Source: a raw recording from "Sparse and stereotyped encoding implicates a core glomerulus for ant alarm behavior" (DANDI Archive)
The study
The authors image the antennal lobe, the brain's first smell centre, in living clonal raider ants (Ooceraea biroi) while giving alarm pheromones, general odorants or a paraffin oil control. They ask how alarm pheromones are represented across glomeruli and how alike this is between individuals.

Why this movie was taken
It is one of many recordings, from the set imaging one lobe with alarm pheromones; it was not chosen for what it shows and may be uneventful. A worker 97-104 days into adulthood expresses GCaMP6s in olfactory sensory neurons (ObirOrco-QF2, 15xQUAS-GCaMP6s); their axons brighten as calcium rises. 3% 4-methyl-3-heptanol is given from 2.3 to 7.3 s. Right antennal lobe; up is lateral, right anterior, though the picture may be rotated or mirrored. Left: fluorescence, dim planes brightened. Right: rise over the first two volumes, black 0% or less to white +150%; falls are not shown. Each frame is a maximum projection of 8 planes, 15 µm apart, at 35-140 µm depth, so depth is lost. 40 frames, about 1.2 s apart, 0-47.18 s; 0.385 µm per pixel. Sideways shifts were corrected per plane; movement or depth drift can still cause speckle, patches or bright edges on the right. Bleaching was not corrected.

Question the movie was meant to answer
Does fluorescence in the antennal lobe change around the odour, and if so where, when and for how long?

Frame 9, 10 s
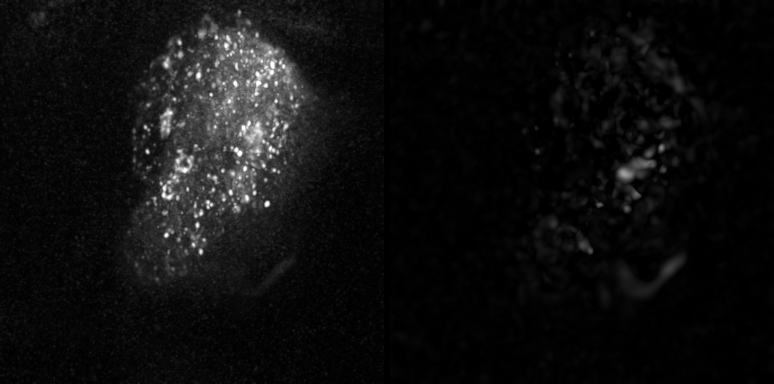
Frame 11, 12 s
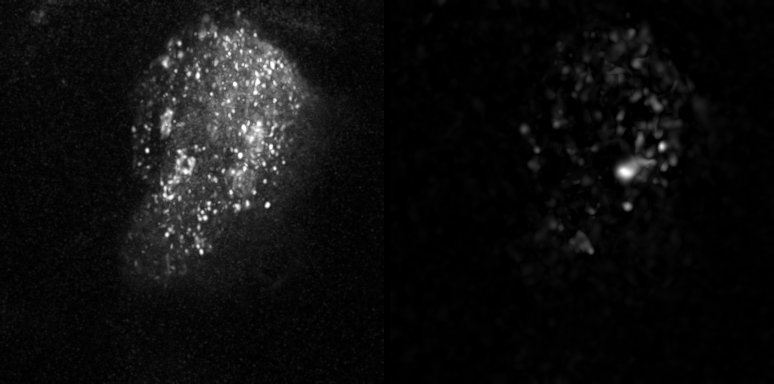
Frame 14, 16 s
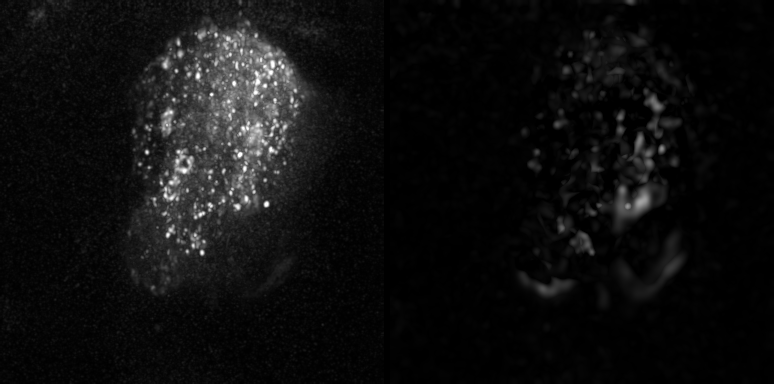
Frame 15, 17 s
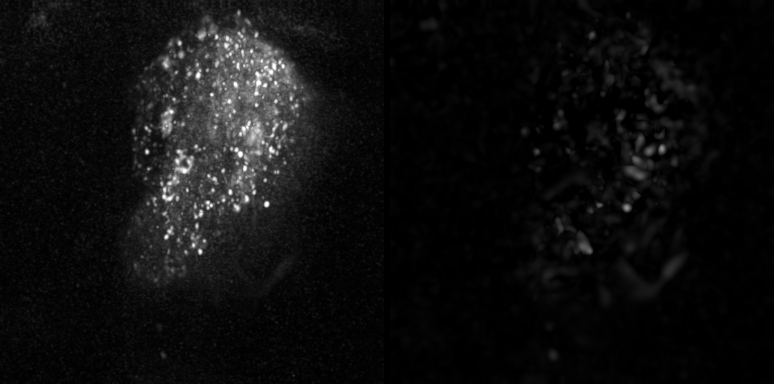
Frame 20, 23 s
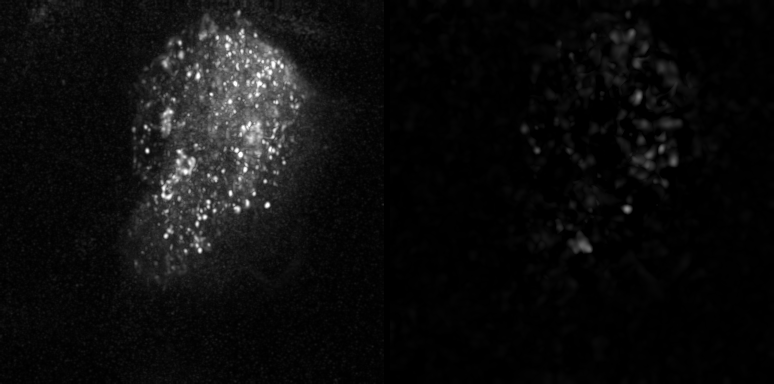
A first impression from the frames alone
A small group of sensory terminals outlasts the pheromone pulse by about 25 s. Frames: the arm and the compact spot at its anterior end step up at 10 s. The spot is brightest at 12-15 s, then falls unevenly and is still visible at 29-33 s. Unlike the core and edge patch, neither switches fully off between volumes. Knowledge: GCaMP6s usually falls within a few seconds once firing stops, so the indicator alone is unlikely to explain the tail. Inference: odour may linger at the antenna, these neurons may keep firing, or a lasting depth offset may add to a shorter response. An alarm signal that outlasts its stimulus would matter for behaviour.

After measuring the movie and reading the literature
One tiny sensory spot glows after alarm scent
In one recording of an ant's smell centre, a speck about a micrometre across doubled in brightness 6-8 seconds after the alarm scent valve opened and faded over tens of seconds, but it did not clearly repeat in the same ant's other trial, and similar jumps occur at unrelated times.

The tests that would settle this are missing or came out against it. No paraffin oil trial, odour sensor or red reference was available, the eight planes are collapsed, and in the same ant's other trial with the same odour the registered spot is flat. One nearby pixel group there does rise at the right time, but it was chosen for rising and is noisy before the odour.

What is seen is one punctum about a micrometre across. It is flat in frames 3-7, rises 25% at 8 s and 113% at 10 s, stays near double for 15-20 s and is still raised at the end. It was also 13-26% up in frames 1-2. A punctum 1.6 um away does not rise and the surroundings do not slide sideways. It stands 117% above the best depth-matched earlier frame, though most other matches are poor, and no fit accepts a decay of 10 s or less. None of 16 neighbours shares its time course, so this is one spot, not a shown group. The arm is weaker evidence: it had already stepped up at frame 3, which is a baseline offset, and its later duration cannot be fixed.

Could the processing have produced it? Yes, in part. A maximum projection of widely spaced planes, each shifted separately, turns a small depth change into a bright spot. A detector that recovers the spot finds seven sustained jumps in this movie; five start after frame 11 and three of those are larger. In another movie of this ant, 28 of 28 jumps fall at frames 9-11, as the lobe pattern itself shifts. A jump at odour time is therefore not proof of a response. The two-volume baseline made the colour panel worse; the spot was measured on the fluorescence panel.

I hold a real local calcium rise at about 50% and displacement at about 40%. If real, its lateness need not mean persistent firing: the group's later paper places baseline at frames 1-5 and peak at 9-14, so odour probably reaches the antenna seconds after the valve opens (inference), and '25 s after the pulse' is too long. Whether odour lingers, neurons keep firing or calcium clears slowly is untested.

Prolonged calcium in fly sensory axons is published (PMC5960692), and a slowly declining ant alarm glomerulus is reported for a general odorant (PMC11265976). What would be new is only the single-punctum scale at low dose, in one trial. The source paper could not be opened.

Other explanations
1) Local depth or tissue displacement brought a bright punctum into one of 8 planes (about 40%). For: 5 of 7 sustained jumps in this movie start later than frame 11; the local peak moves from (273,150) to (270,148) and back in the dimmer frames 27 and 31-33; planes were shifted separately, so the flat neighbour may lie in another plane; in rec_16005366, 28 of 28 jumps fall at frames 9-11, where the lobe pattern itself jumps (correlation 0.86 to 0.66), so odour-time jumps can be movement. Against: checks above. 
2) Neurons keep firing after the odour is gone (about 7%). For: accepted decay 15 s or more. Against: arrival and clearance unmeasured; no clear repeat. 
3) Arm: baseline offset explains much of its lasting brightness (about 65%), since it steps at frame 3, like the punctum at (237,207), which jumps +91% and stays up. 
4) Bleaching cannot make a rise; lobe mean falls about 107 to 97 display units.

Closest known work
PMC11265976 (opened), nearest: same ant line, indicator and rig; peak frames 9-14, area summed over frames 6-40; PGb responses to 3-hexanone declined more slowly in old ants. Differs: whole glomeruli, a general odorant for the slow decline, 48% odour, ants 15-61 days old. 
PMC5960692 (opened): fly sensory axons give 'on', 'off' and 'prolonged' responses (medians 25, 44, 27%); prolonged means not down to 37% within 5 s of offset. Same: axonal calcium outlasting odour. Differs: fly, general odorants, glomerulus scale, pulse checked with a photoionisation detector. 
PMC13066794, PMC5457525 (not opened, abstracts): long post-odour circuit activity in locust or mouse. 
Left as new: only the single-punctum scale at 3% pheromone, in 1 trial.

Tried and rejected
Colour panel alone: baseline is two volumes and the lobe pattern steps at frame 3 (0.98 to 0.88). First step detector: it merged neighbours and missed the spot, its positive control, so its counts are dropped in favour of a check. Fast decay (10 s or less) of the spot: rejected. A lasting group: 0 of 16 neighbours; p2 is best fitted by 2-3 s, though one of four models allows up to 100 s. My first draft used onsets at frames 7-9 in other movies as support; those points were chosen partly for their onset, so that is circular and withdrawn. In a check onsets fall at frames 9-11 in 28 of 28 jumps (rec_16005366), 0 of 37 (rec_15996786), 1 of 6 (rec_16004640), 1 of 4 (rec_15995037) and 0 of 1 (rec_15991143).

